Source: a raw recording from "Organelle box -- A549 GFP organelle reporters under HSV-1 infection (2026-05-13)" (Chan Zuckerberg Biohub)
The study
Live A549 human lung adenocarcinoma cells, each well carrying one GFP-tagged organelle marker, were filmed uninfected or with mCherry-tagged herpes simplex virus 1 (HSV-1) at MOI 3, on a spinning-disk confocal.

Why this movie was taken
It is one of 16 fields from infected well C5, part of a collection imaging several organelle markers with and without virus; nine uninfected fields with this marker come from well D5. Top left: GFP-tagged RAB11A, a marker for recycling endosomes (maximum projection, which may not span the cells' whole depth). Top right: label-free phase, reconstructed from brightfield, one plane. Bottom left: the virus's mCherry, which fills infected cells, one plane. Bottom right: Hoechst (DNA), one plane. There are 8 frames, at 0, 3, 6, 9, 12, 15, 18 and 21 h after virus was added; 0.352 µm per pixel. Cells can move, divide or detach unseen between frames. Fluorescence is reduced in size and shown at gamma 0.7 with fixed contrast; the brightest parts can saturate. Bleaching, drift and focus were not corrected. Fields of one well may overlap and are not independent replicates. The recording was not chosen for what it shows and may be uneventful.

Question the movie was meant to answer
Do the RAB11A signal, cell shape, viral mCherry and DNA stain change over 21 h after virus is added, and if so, when and in which cells?

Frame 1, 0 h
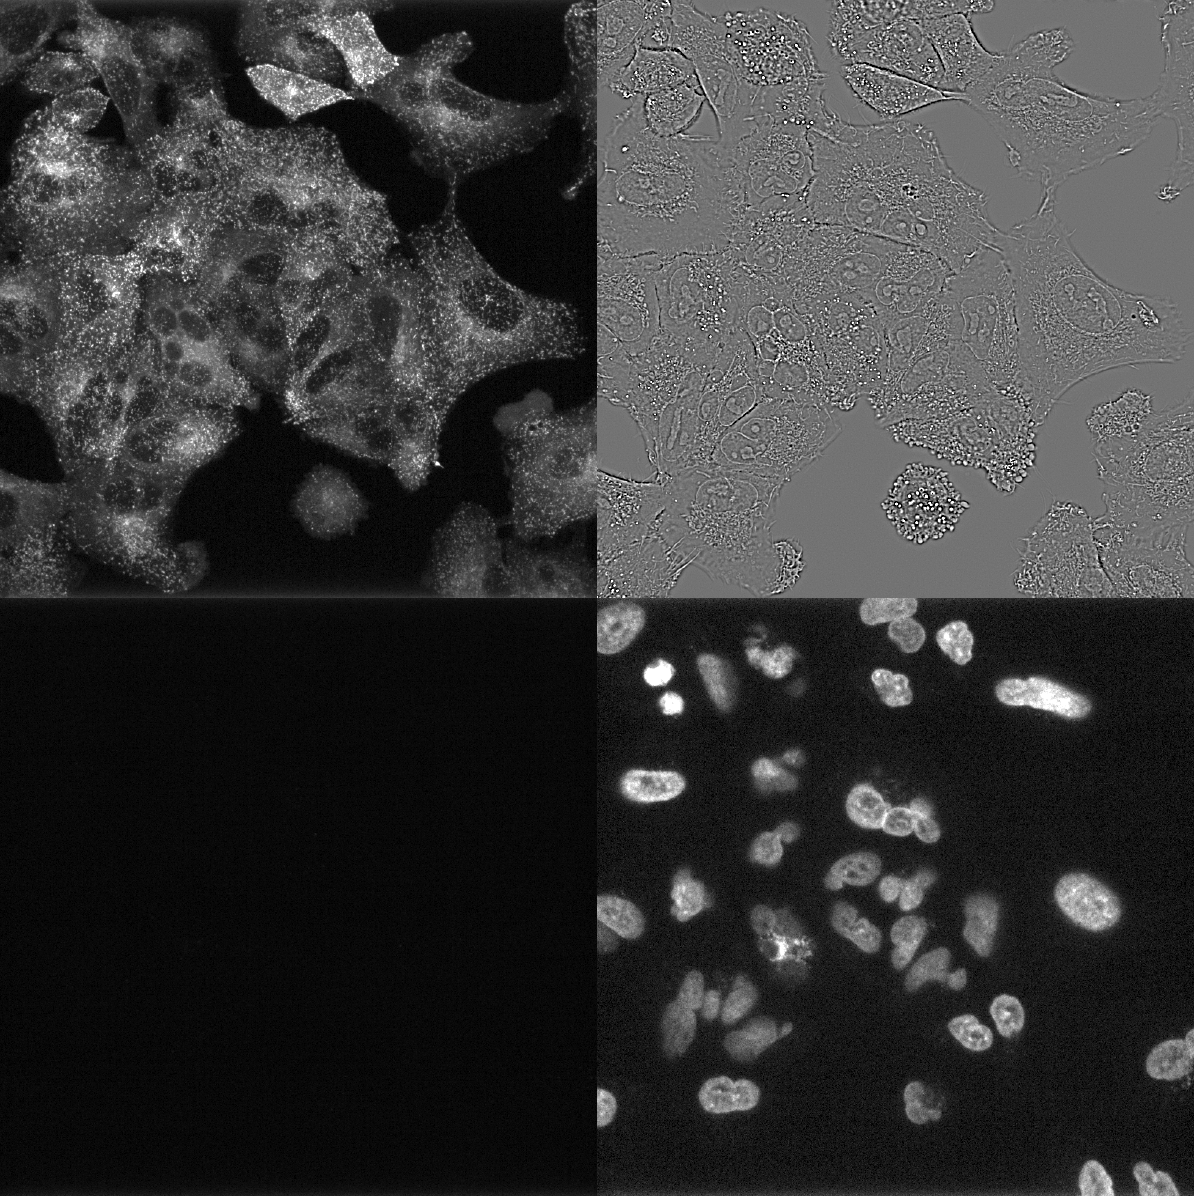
These A549 lung epithelial cells are caught at the moment virus is added, with their recycling system still running without visible viral gene expression. RAB11A is a small GTPase that, when GTP-bound, recruits motors and tethers to recycling endosomes, which return receptors and membrane to the surface from a store near the centrosome. The tagged RAB11A fits that layout: puncta are scattered to the cell margins, many cells have a denser pool beside the nucleus, and nuclei are largely excluded. Levels differ between cells, probably through differences in expression and cell thickness.

HSV-1 delivers its DNA to the nucleus, replicates there, and acquires its final envelope from cytoplasmic membranes; other work implicates endocytic and recycling membranes in that step. The movie can therefore test whether RAB11A redistributes as infection proceeds. The mCherry is at background, as expected before the virus has made its reporter, so infected cells cannot yet be identified.

Most cells are spread in a cohesive island, but the population is already uneven. Many nuclei are lobed or clustered, some cells are granular and one is isolated and rounded. Two compact, intensely Hoechst-stained nuclei could be newly divided daughters or dying cells. Such features predate any visible infection and cannot later be credited to the virus by themselves.

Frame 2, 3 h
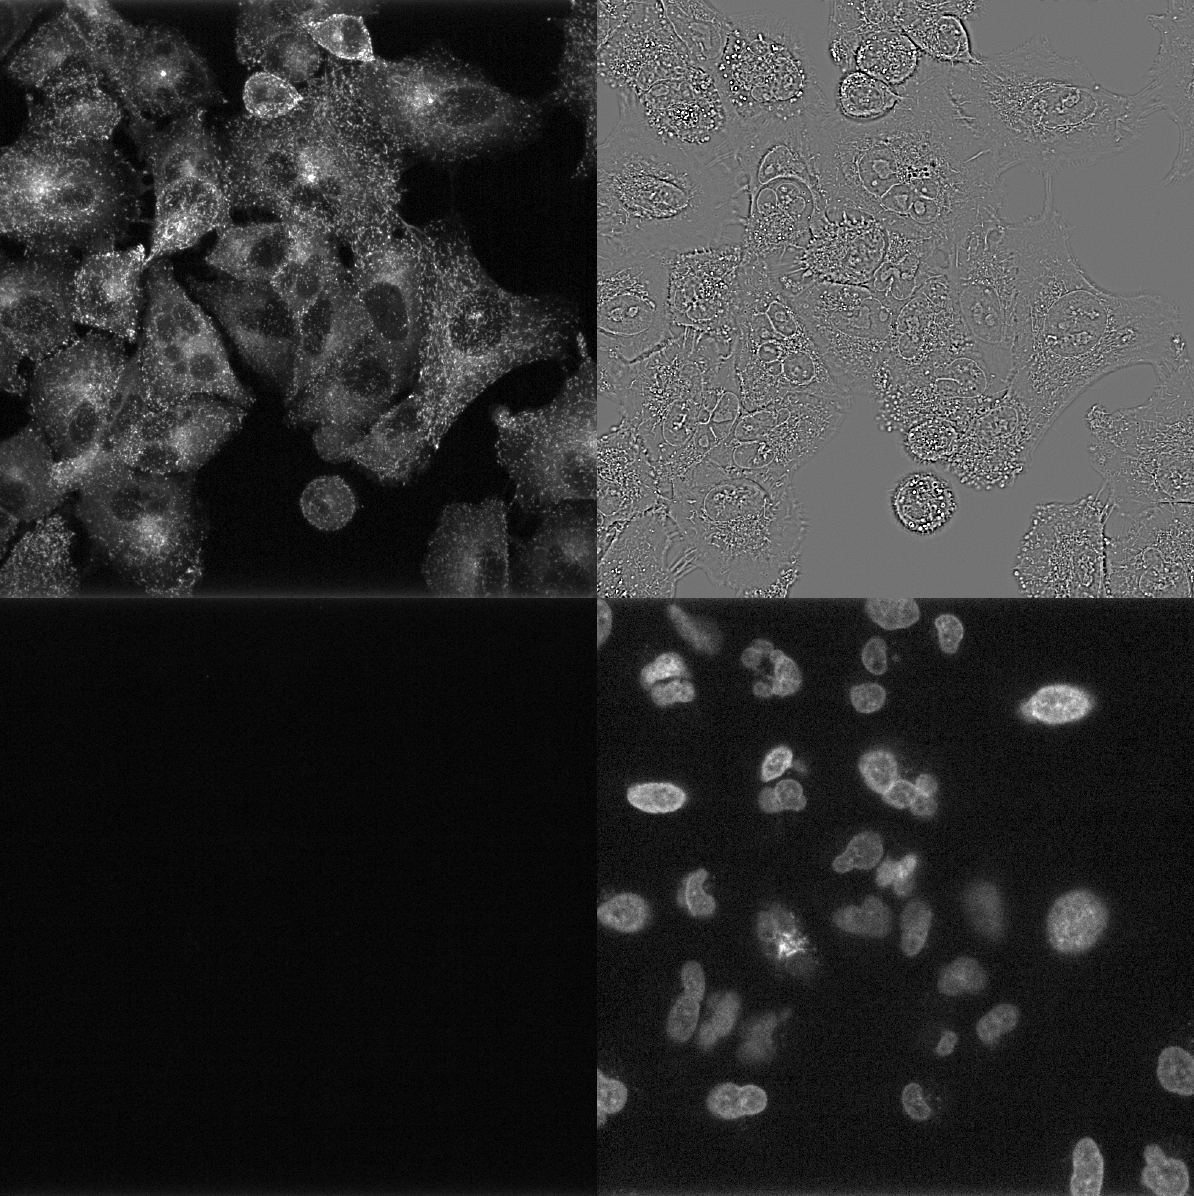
The A549 cells are remodelling their shape and recycling compartments, still without detectable viral reporter. mCherry remains at background, which fits virus entry and early gene expression that cannot be seen here, since the reporter must be made and mature. It does not show which cells are infected.

RAB11A is now drawn into a compact juxtanuclear focus in several spread cells, while puncta persist out to their margins. This probably reflects dynein-driven gathering of recycling endosomes near the centrosome. Ordinary cycling or the medium change could do the same, so it cannot yet be credited to HSV-1.

The two compact nuclei have become a larger, dimmer, closely apposed pair, favouring daughters decondensing after mitosis over dying cells. Elsewhere, one strongly labelled spindle-shaped cell has rounded up, the isolated cell has contracted, and gaps have opened in the island, suggesting local loss of spreading or adhesion. Hoechst is dimmer in many nuclei, but bleaching or focus could explain this.

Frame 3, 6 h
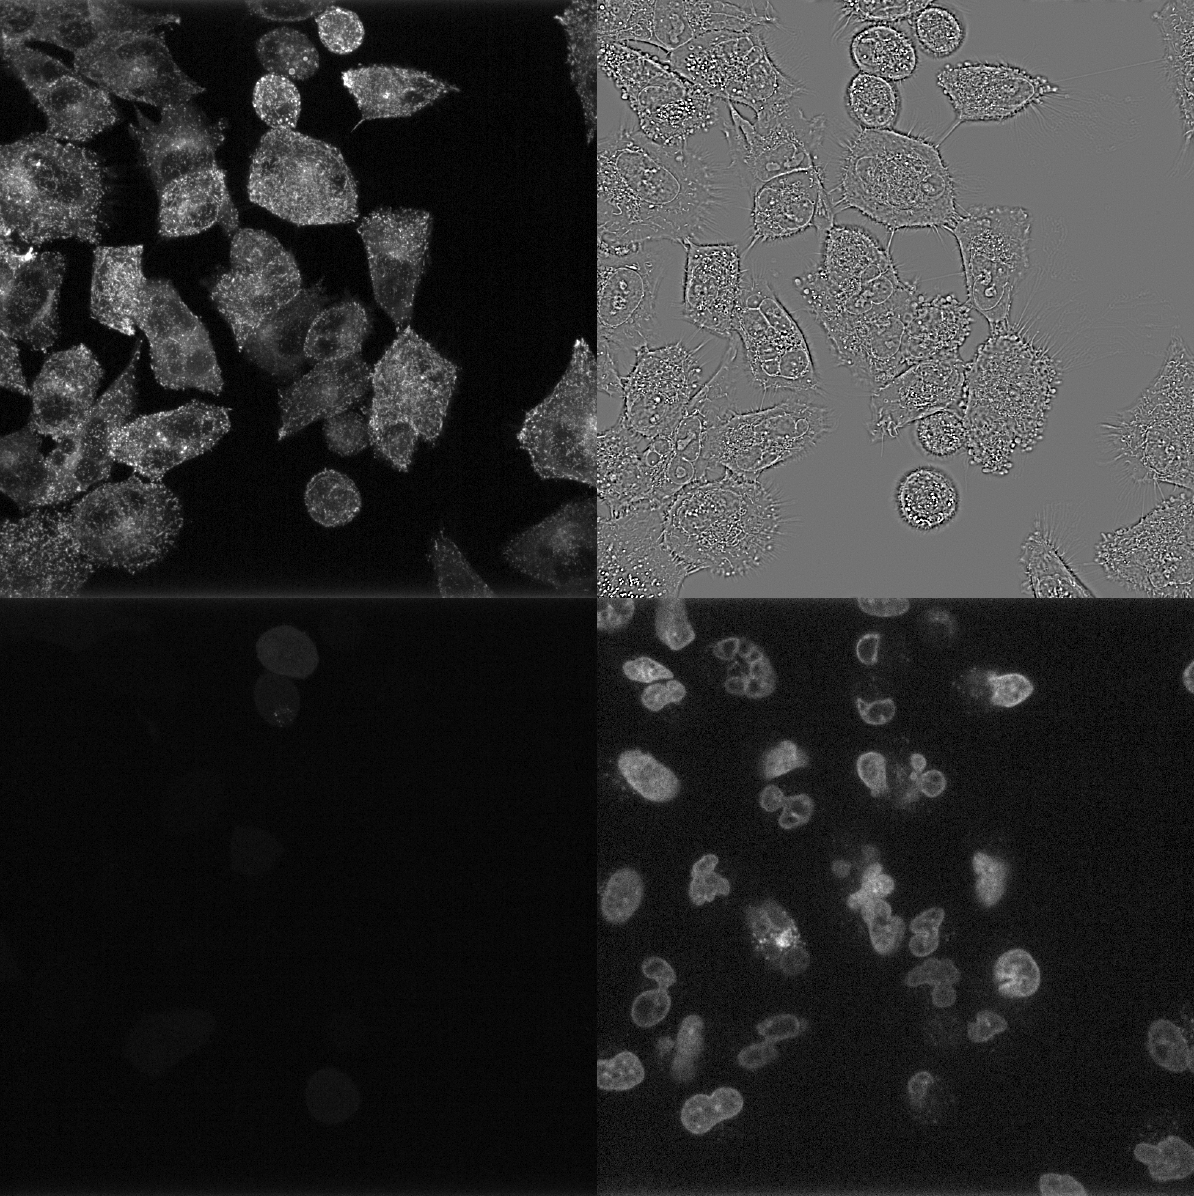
The infection has reached detectable viral gene expression: mCherry is faint but above background in two touching rounded cells, the isolated round cell and a few others. Most cells are still dark, but reporter lag means they could be infected too.

The island is coming apart as cells contract and pull away from neighbours, leaving thin retraction fibres; the area the cells cover falls from about 76% to 55% of the field in 3 h. This fits HSV-1's early cytopathic effect, in which actin and adhesions are remodelled. Many contracting cells lack clear mCherry. Uninfected cells in a separate well keep spreading and close their gaps over the same hours, so a stress shared by all wells is unlikely; infection ahead of visible reporter, or the inoculum itself, is more probable.

RAB11A has lost its compact juxtanuclear focus in several cells, and puncta now fill the cell bodies. Recycling endosomes have probably dispersed from the centrosome, although rounding also stacks more puncta into each projection.

In the two touching mCherry-positive cells, Hoechst now forms a rim or crescent around a dark interior. Probably viral replication compartments are pushing host chromatin to the nuclear edge, as other work describes (PMC6832731). Other nuclei also show dark holes, but many were lobed beforehand.

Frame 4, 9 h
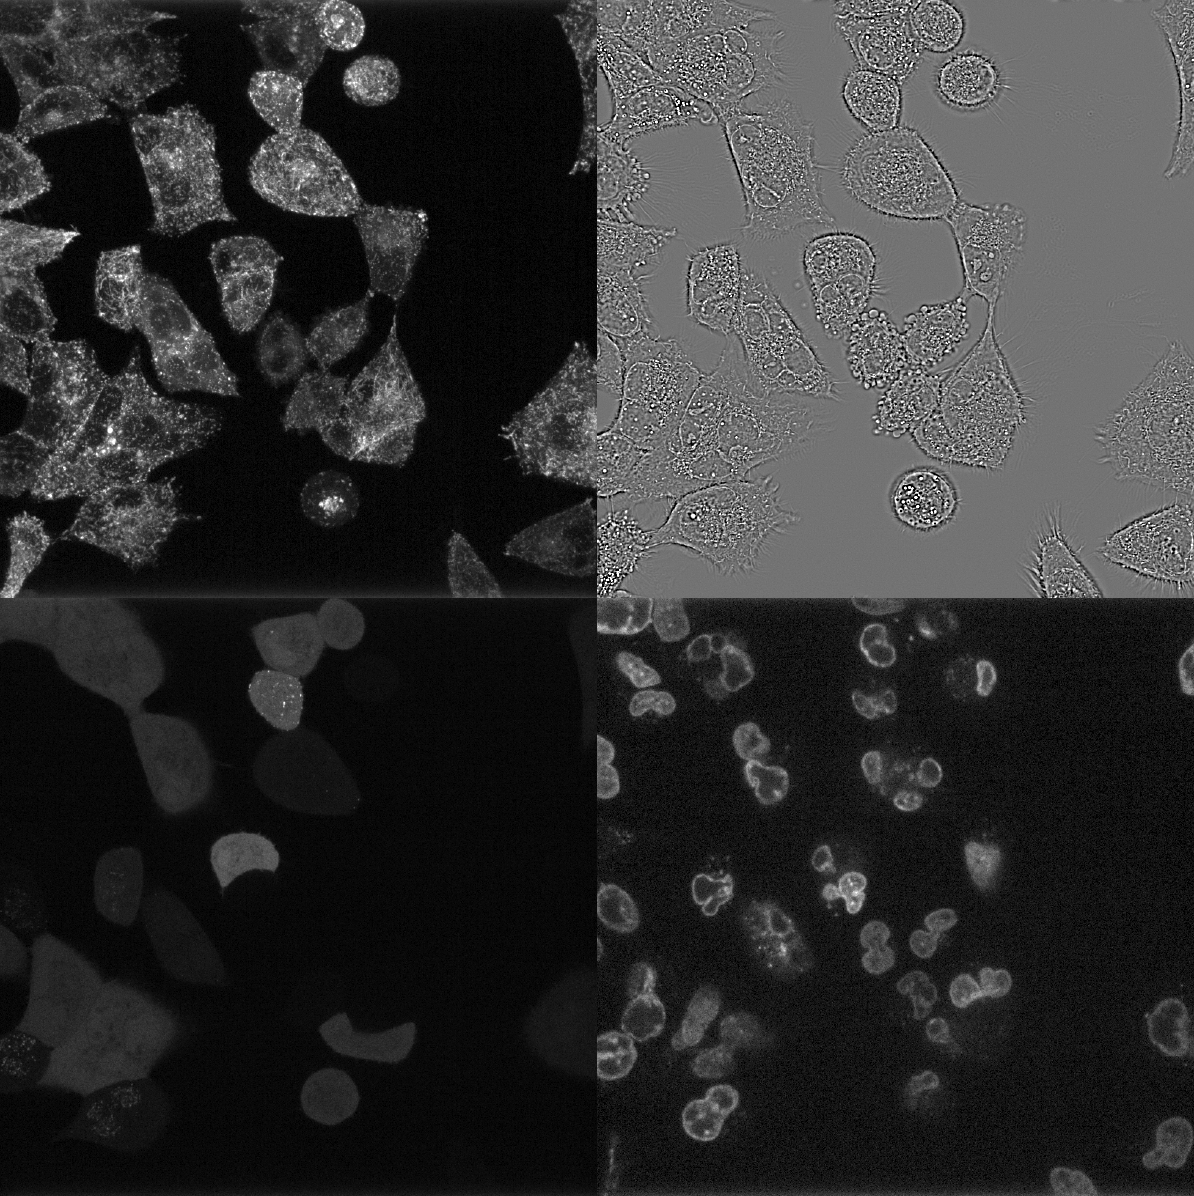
Viral gene expression has spread through much of the population: mCherry now fills many cells at very different levels, including spread ones that were dark at 6 h, and occupies about half the cell-covered area. This supports reporter lag. Unequal virus input or infection timing probably explains the range. In two dim cells fine mCherry granules crowd inside the nuclei, so part of the viral signal is nuclear.

RAB11A compartments are reorganising in divergent ways. In several cells, puncta have given way to curved, thread-like arrays, probably recycling tubules or vesicles aligned along microtubules. These threads appear in cells with dim or undetectable mCherry, while spread mCherry-positive neighbours stay punctate, and some uninfected cells carry threads too, so they are not a specific mark of infection. The isolated round cell instead has gathered its scattered RAB11A into one bright cluster as its mCherry rose, so dispersal is not the general outcome.

More nuclei show Hoechst rims around dark interiors, consistent with expanding replication compartments. A cell that had shrunk from well spread to a spindle by 6 h has now rounded with barely detectable mCherry, and several dark cells are knobbly and compact; early infection or stress could explain both. Some mCherry-positive cells remain well spread, so expression does not immediately force rounding.

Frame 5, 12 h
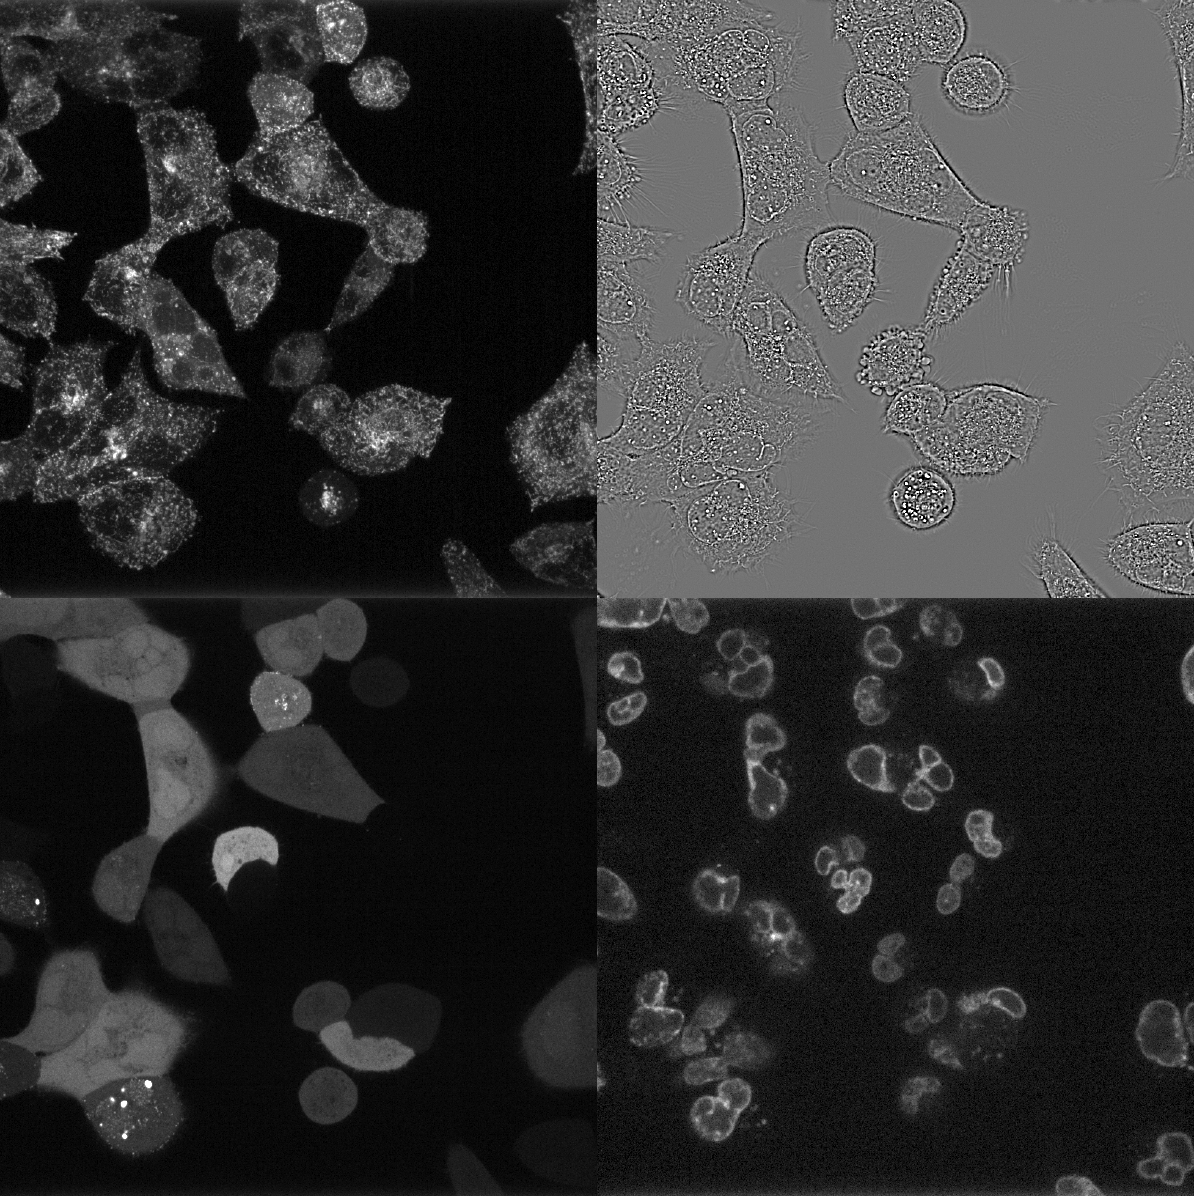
Infection has become a broad, asynchronous expression phase: mCherry has risen in nearly every cell already positive, and several dark cells now show it faintly. Two cell pairs that look closely joined in phase keep sharp mCherry borders, so their cytoplasms have not mixed. One dark partner has become faintly positive; the other, in the teardrop-shaped pair, is barely above background.

Contraction is partly reversible. The egg-shaped cell has re-spread while gaining mCherry, and a knobbly cell has smoothed, although another still blebs. Early rounding was therefore not simply a step toward death.

RAB11A threads have partly given way to puncta, though some remain in dim cells, and juxtanuclear clusters stand out in several spread mCherry-positive cells. Recycling endosomes are probably being gathered again by dynein, perhaps near membranes used for viral envelopment, but re-spreading alone could also do this.

More nuclei are enlarged Hoechst rims around dark interiors, supporting growing replication compartments. In one cell, a few large, intense mCherry bodies now lie within or against the Hoechst rim, where fine nuclear granules were before. Viral reporter is probably condensing into nuclear aggregates or bodies. Another, rounded cell has bodies beside its indented nucleus, so not all are nuclear.

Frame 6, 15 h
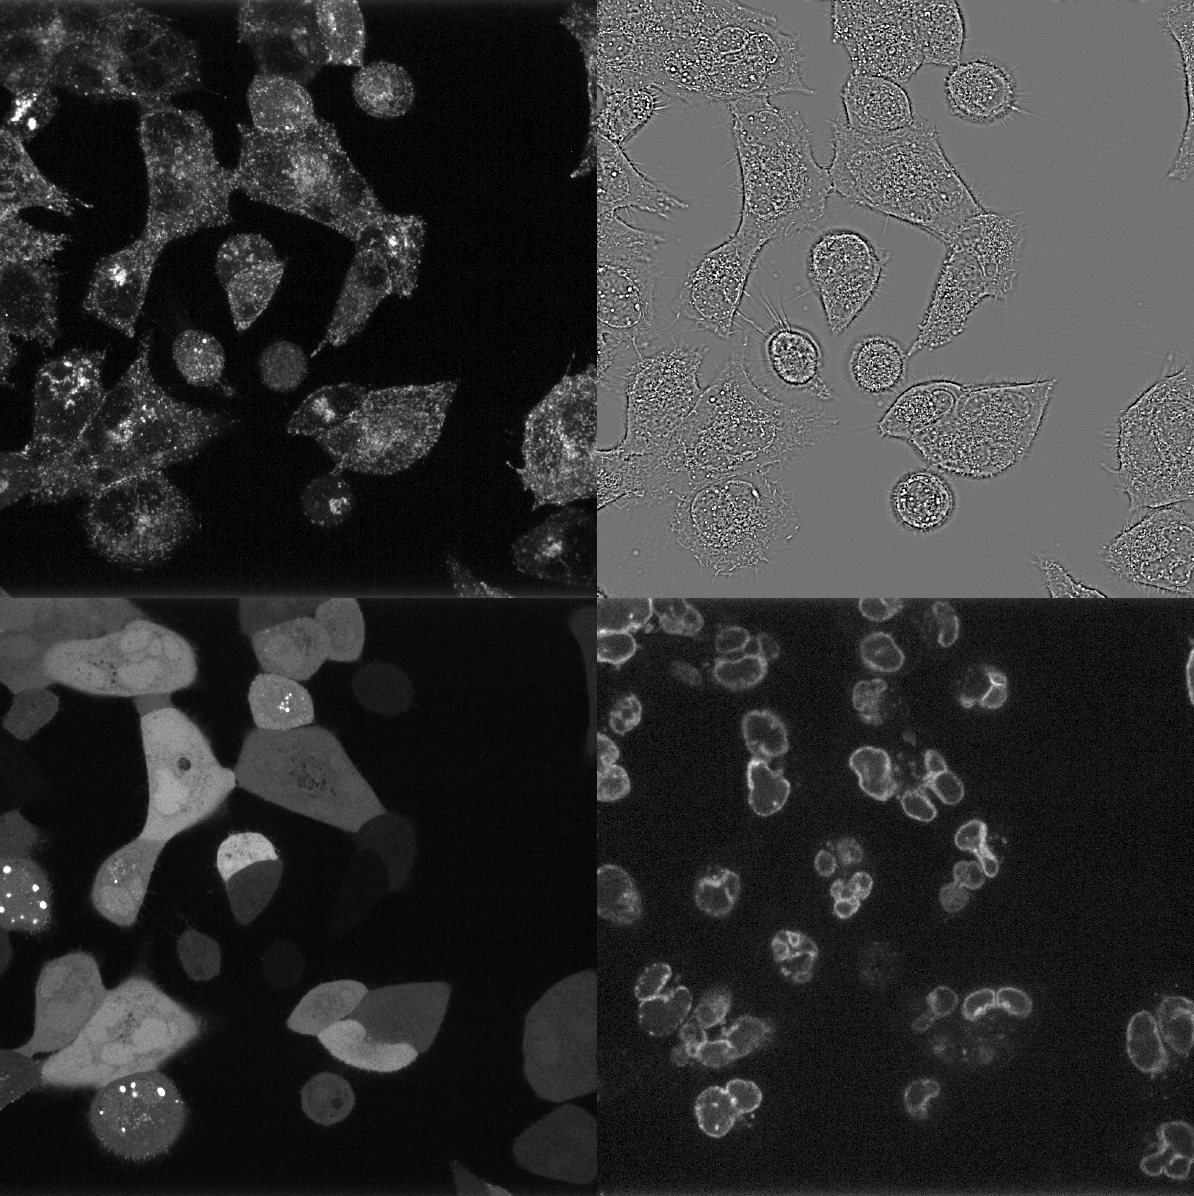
The infection is still recruiting cells into expression. The late partner of the teardrop-shaped pair now clearly makes mCherry, as do a few neighbours that were dark, while its border with the bright partner stays sharp. That points to delayed expression rather than resistance or cytoplasmic mixing.

RAB11A has condensed further into bright juxtanuclear clusters in several mCherry-positive cells, although the tall spread cell has lost its compact focus. In two large spread cells the cluster lies where small compartments exclude mCherry, and in one, RAB11A begins to outline round vesicles. Recycling endosomes are probably gathering and swelling near the centrosome, possibly at viral envelopment sites, but virions are not visible here.

Shape changes remain divergent: one spread, dimly positive cell has collapsed into a ball with retraction fibres, its lobed nuclei packed together, while the blebbing cell has become a smooth sphere with very faint Hoechst, from dying or lying out of focus. Hoechst rims also mark a barely positive round cell, so they do not scale with mCherry.

Large mCherry bodies have multiplied in a second cell, again mostly studding the edge of its nucleus. Condensation of viral reporter in the nucleus is therefore recurring, though in a minority of cells.

